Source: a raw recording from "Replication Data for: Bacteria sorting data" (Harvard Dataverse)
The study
The deposit holds the videos and images taken of group A Streptococcus inside a deterministic lateral displacement (DLD) device, device 1 of the paper, and in batch. A DLD device is a microfluidic pillar array that sorts particles by effective size. The species is non-motile, so movement is passive; whether the bacteria were alive is not recorded.

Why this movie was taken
It is one of several short clips of passages along pillar rows; others show outlets and a reservoir. The authors cropped it to about two rows, probably in the section with the first critical diameter. Flow runs left to right. Large fixed circles are pillars; small moving objects are inferred to be bacteria or clusters. Top: transmitted light, probably brightfield, 40X by file name. Bottom: the same frames, smoothed, with static background and pillar vibration subtracted; mid-grey is no change, dark and bright are optical contrast, and faint pillar outlines are artefacts. All 215 frames are shown. Frame interval, duration, pixel size, strain and flow rate are unknown; no stimulus is recorded. The source is JPEG-compressed.

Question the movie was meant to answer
What path do bacteria carried by the flow take relative to the pillar rows?

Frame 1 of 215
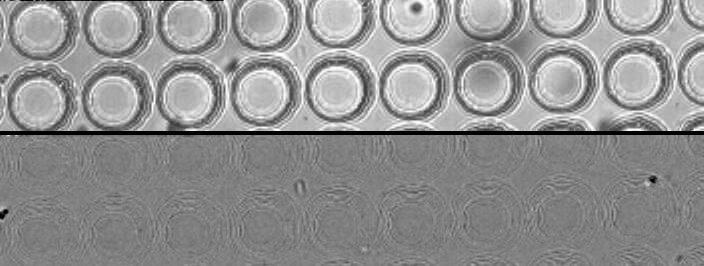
Group A Streptococcus is a non-motile coccus. It divides along one axis, and incompletely separated daughters form pairs and chains, so a population contains particles of different lengths but similar width. Here the bacteria are passive cargo in fluid moving through a pillar array whose rows climb slightly along the flow. In DLD generally, a particle with a small effective size follows its streamline and periodically slips between pillars into the next lane (zigzag mode). One above the critical size is pushed off each pillar and stays with its row (bump mode). For a chain, effective size depends on how it rotates in the shear near a pillar, so orientation matters as well as length. The clip asks which of these paths the bacteria take.

At the start, the lane between the two rows holds a faint, elongated object, isolated by background subtraction and lying roughly across the flow. It is probably a short chain or pair, though individual cocci are not resolved and a defocused particle could look similar. Darker compact objects, perhaps clusters or debris, sit at the upstream edge and beside a downstream pillar. Dark patches between pillars that vanish after subtraction are probably stuck material. A single frame cannot yet show any path.

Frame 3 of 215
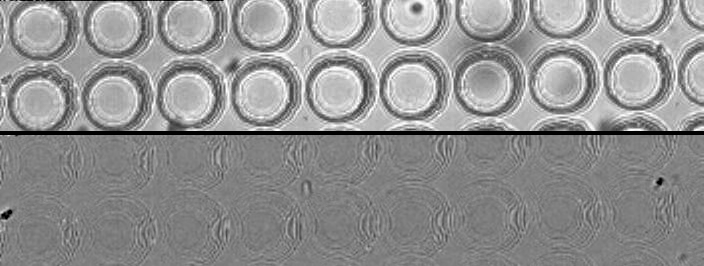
The fluid is carrying all the tracked bacteria-like particles downstream at different speeds, so the dark objects are suspended cargo, not attached to the pillars. The particle rounding the downstream shoulder of a pillar and the faint one in the open space between pillar columns advance about equally, but the first curves slightly toward the gap behind its pillar while the faint one runs straight. The dark one approaching a pillar from upstream moves less than half as far. Its lag fits laminar flow, which slows ahead of a pillar face, although depth in the channel could also contribute.

The upstream particle now shows two or three joined lobes lying oblique to the flow, the form expected of a short streptococcal chain or small cluster, though single cocci remain unresolved. The faint particle keeps its crosswise orientation, so any rotation is too small to see here. None has yet passed a gap, so bump and zigzag modes cannot be told apart.

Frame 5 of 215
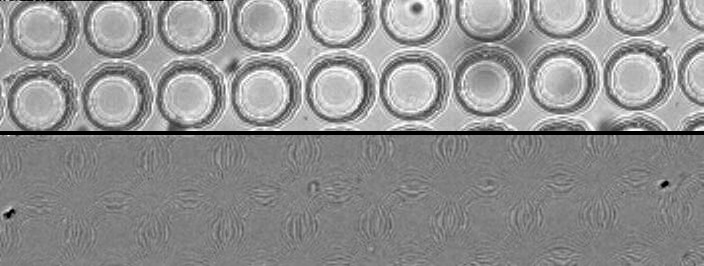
The shear beside a pillar now appears to be turning a bacterium-like particle. The dark one leaving the downstream shoulder of the lower-row pillar swings from a steep, irregular outline to a compact rod lying closer to the flow. It turns clockwise, as expected if fluid farther from the pillar wall outruns fluid near it. It may be a pair or short chain, although tumbling in depth could also change its outline. Its path keeps bending toward the gap behind that pillar. This could be the start of a zigzag step or only the streamline relaxing into the wider space.

The two faster particles, level until now, separate: the faint one speeds up as it nears the constriction between the rows, while this one slows in the widening space, which supports local lane geometry as a main control on speed. The lobed upstream particle remains slowest and holds its oblique angle, drifting slightly toward the lane side of its pillar. None has yet completed a passage that settles bump versus zigzag.

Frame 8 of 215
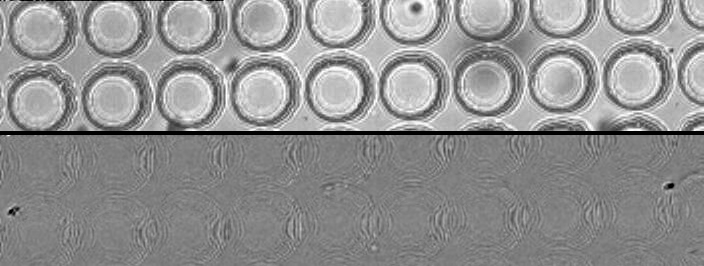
The fluid is drawing the faint bacterium-like particle into the constriction between the two rows and apparently swinging it into line with the flow. It loses its crosswise outline and becomes a low streak along the lane-facing side of a lower-row pillar, with its largest advance in the last step. A short chain would behave this way: accelerating flow stretches along the stream, while wall shear turns the chain. Its contrast overlaps residual pillar edges here, so its angle and distance from the wall are uncertain.

The dark rod downstream has slowed to roughly the pace of the lobed upstream particle. It now lies nearly along the flow in the mouth of the gap between two lower-row pillars, where fluid probably slows ahead of the next pillar. It has sunk only slightly, so it could still slip through or be carried over that pillar. The lobed particle creeps toward the lane, as if starting around its pillar.

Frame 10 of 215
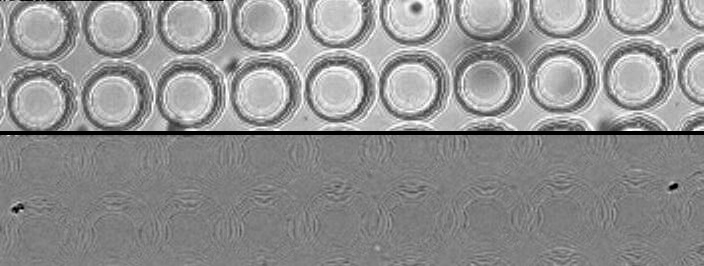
The fluid has slowed the dark, rod-shaped bacterium-like particle to about half its first speed in the mouth of the gap between two lower-row pillars. It keeps advancing in small, steady steps while its sinking levels off, as expected where flow slows ahead of the next pillar and splits around it. Its clockwise turn has stopped, and it holds a shallow tilt with its downstream end raised toward the lane, roughly along streamlines that would climb over the next pillar. The levelling path hints that it may be carried over that pillar, but it has not committed, so bump versus zigzag stays open.

The lobed upstream particle does the reverse, speeding up and moving toward the lane as it starts around its pillar's upstream shoulder. Its lobes stay together, so the flow is not visibly breaking up the chain or cluster.

The faint particle, hard to separate from the residual pillar edges, is apparently reaching the narrowest part of the constriction as a flat streak, which supports its alignment with the fast flow.

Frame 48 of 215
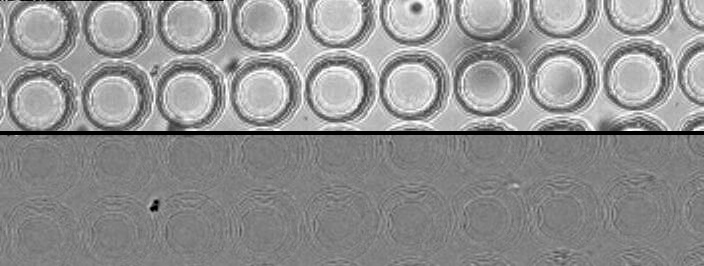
The row has carried the lobed, chain-like bacterial particle over two pillars, and the shear beside each one turns it. Followed without a break, it passes the first two lower-row pillars on the lane side and climbs with the row. It lies almost along the flow at each crown, turns clockwise down the downstream shoulder until it stands crosswise, then tips past crosswise in the gap mouth: about half a turn per pillar. Faster fluid away from the wall would drive this rotation, though turning in depth could also alter its outline. It slows in each gap mouth, and at the second its sinking levels off again, though it has yet to clear this gap.

The dark rod does not drop into the gap it had reached. It climbs onto the lane side of the next pillar and leaves near frame 26.

The faint particle behaves differently. Travelling along the middle of the lane, it stays nearly level while the row climbs beneath it, so it comes closer to the row from one gap to the next. That is what a particle following its streamline should do, so it contrasts with the chain.

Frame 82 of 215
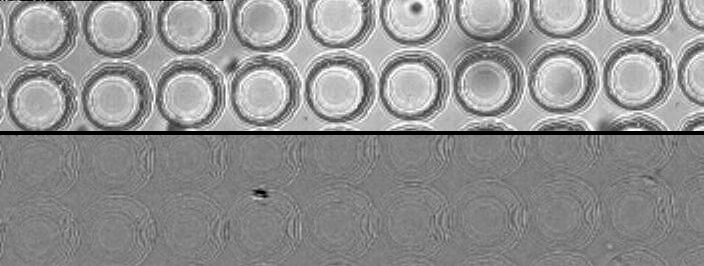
The row is carrying the chain-like bacterial particle along its lane side, which strengthens the case for bump mode. The particle cleared the second gap, passed the third pillar and now climbs out of the third gap mouth onto the lane side of the fourth. It met both gap mouths at nearly the same distance from the row, so it rose most of the way with it. A particle following its streamline would instead lose about one twenty-fourth of a pillar spacing per gap.

The flow again turns it clockwise: it goes flat at the third crown, crosswise on the far shoulder, then oblique with its downstream end raised, and almost parallel to the wall as its steps roughly double toward the next constriction. Tumbling therefore recurs at each pillar so far. Its thinness in the third gap mouth is unreliable, because stuck material there disturbs the subtraction.

The faint particle downstream also passes the eighth and ninth pillars on the lane side. It has continued to come closer to the row, now crossing the gap between them at almost the chain's distance. A small one travels in the lane below, also nearly level while the rows climb.

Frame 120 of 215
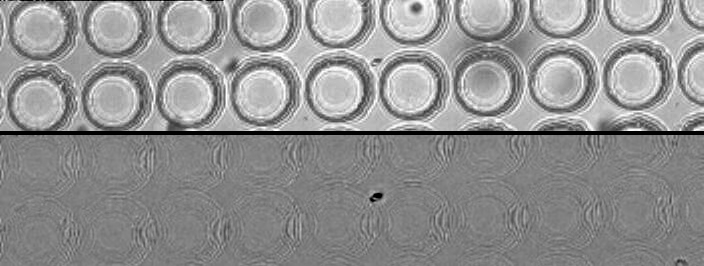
The row has carried the chain-like bacterial particle past another pillar. It cleared the fourth gap, rounded the lane side of the fifth lower-row pillar and now sits in the mouth of the next gap. Its height above the row is about the same as in the previous gap mouths, which further supports bump mode, though it has yet to clear this one.

Rounding the downstream shoulder, the particle stands crosswise, then turns clockwise as its outer end, the darker and larger lobe, swings downstream. Turning and forward motion slow together, and it settles oblique with its downstream end raised while its sinking levels off. This fits weaker shear and slower fluid in the wider gap mouth. The turn adds up to about half a revolution per pillar, as at the earlier ones. Its lobes stay joined, so the flow shows no sign of breaking it apart.

The faint particle crosses the last gap in view near its lane side and leaves around frame 100. It is now hardly sinking relative to the row, so it may be starting to follow it, but the clip cannot show whether that lasts. Farther down, another object creeps along the next row.

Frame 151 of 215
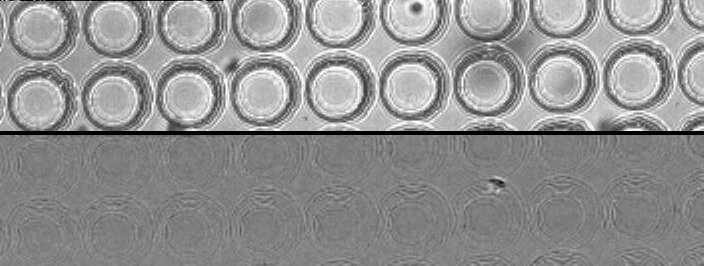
The row keeps carrying the chain-like bacterial particle on its lane side. It cleared the fifth gap, passed the sixth pillar and has now crossed the next gap to the crown of the seventh. It has risen at least as much as the row, so it is not sinking toward the pillars, as bump mode predicts. This kept height is the evidence that counts: the row climbs only about one lane in twenty-four pillars, so even a zigzag particle would rarely drop through a gap within this clip.

The particle turns crosswise on the sixth pillar's far shoulder, then enters the constriction oblique, downstream end raised, and turns clockwise until it lies along the wall and dips just past the crown. Its steps roughly double as the lane narrows. This repeats the earlier sequence, supporting recurrent tumbling by wall shear. Its weaker darkness and new bright flank appear as it enters the dim, out-of-focus patch beside the seventh pillar, so they are probably optical; nothing shows the chain breaking.

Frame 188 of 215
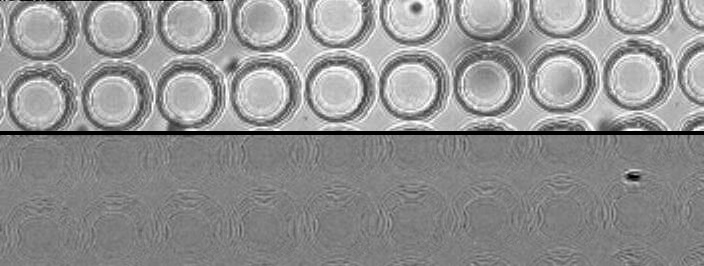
The row is still carrying the chain-like bacterial particle on its lane side, now to the crown of the ninth lower-row pillar. It passed the eighth pillar lying flat at its crown and has cleared the gap behind it. From the seventh crown to the ninth it rose about as much as the row did. A zigzag particle should instead lose height relative to the row, so bump mode gains support.

It stands crosswise in the gap mouth, then turns clockwise by nearly a quarter turn until it lies along the wall, while its steps roughly double toward the constriction. The alignment has now come at every crown, one half turn per pillar, so tumbling by wall shear looks regular. Because the particle is flat at the crown, any increase in effective size from a crosswise stance would have to act elsewhere, perhaps in the gap mouth.

Its lobes stay joined and its full darkness is back beyond the dim patch at the seventh pillar, which favours an optical cause for the earlier fading.

Far upstream, a few much fainter, smaller objects move slowly along the same side of the row.

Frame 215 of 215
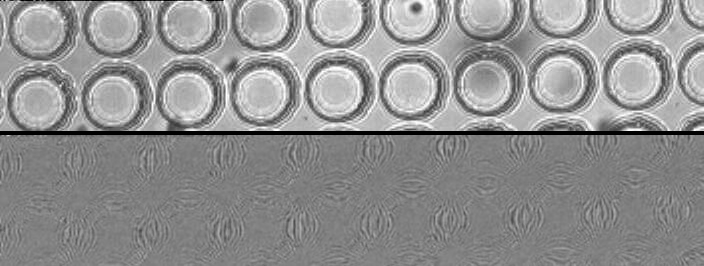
The flow carries the chain-like bacterial particle out of view, still on the lane side of the row. It turns crosswise down the ninth pillar's shoulder and slows in the next gap mouth, oblique with its larger lobe leading and raised. It then climbs toward the tenth pillar, turning clockwise as its steps lengthen, and leaves near frame 211 at about its height at the ninth crown. It therefore clears this gap too, repeating the approach seen at earlier pillars.

Just before it leaves, its leading part lies flat while the trailing lobe still hangs down. Joined cocci could flex this way, but a similar hooked outline showed at earlier crown approaches, where the pillar edge could mimic a bend, as could tumbling in depth. Afterwards only faint, small objects remain, slow in the first gap mouths close to the row, and something still moves along the next row down.

This particle follows the row from the first pillar to the tenth without clearly losing height relative to it. That favours bump mode, but the clip is shorter than one zigzag period, and a single well-followed particle cannot describe the population.

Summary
Group A Streptococcus cannot swim, so its pairs and chains go where fluid and pillar contacts send them. Flow carries several bacteria-like objects along the lane above the lower pillar row. A compact dark rod slows in the last gap mouth, climbs over the next pillar and leaves near frame 26. A faint particle travels mid-lane from the fifth pillar (frame 1) and leaves around frame 100. The best-followed object, probably a short chain or cluster, can be traced without a break from the first pillar (frames 1–16) past the second (37), fourth (82), seventh (149) and ninth (188), leaving near the tenth (211).

At each pillar the chain slows and lies oblique or crosswise in the gap mouth, then turns clockwise and lies flat as it speeds into the constriction, about half a turn per pillar. Wall shear and the changing lane width probably drive this. It rises with the row, and its lobes stay joined. Stuck material between the pillars shows no obvious change.

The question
The movie answers it for one particle. The chain keeps to the lane side of the lower row for its whole length. The row climbs about a third of a pillar spacing from the first gap to the ninth, yet the chain's height above it in the gap mouths stays near 0.4 of a spacing (29.8 to 28.1 pixels, spacing 74), which favours bump mode. The faint particle makes the contrast: starting in mid-lane it stays nearly level, losing about 12 pixels to the row over five gaps while the row rises 15, as a streamline follower would. It levels off only near the chain's height. A small particle in the lower lane also stays nearly level. None of these tracked particles drops between the pillars, but the row climbs about one lane in twenty-four pillars, so a zigzag drop would rarely fall within this clip. In three companion clips the main particle also follows its row. The authors chose and labelled these as displaced, so they cannot give the population's path.

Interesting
1. The chain tumbles regularly, half a turn per pillar, flat at crowns and crosswise in gap mouths (37, 45, 82, 168, 177, 188). Its width may therefore set its size at the crown, while its length acts in the gap mouth. The rotation is sure; the effect on sorting is a guess. Test: track angle and wall distance for chains of known length.

2. The faint particle approaches the row for several gaps, then almost stops sinking at about the height where the rod and the chain ride. It may be meeting the pillars and starting to bump, or still be on its way to a drop. The approach is fairly sure; the capture is weak, resting on the last gap or two. Test: follow such particles over more than twenty-four pillars.

3. The lobes stay joined past every pillar, yet the chain looks hooked near crowns and at exit (80, 128, 209). Cell junctions may be strong but flexible. Cohesion is fairly sure; bending is weak, since the hook recurs beside pillar edges and tumbling in depth could mimic it. Test: image septum- or wall-labelled chains at higher magnification, away from pillar edges, and compare their outlines through one turn.

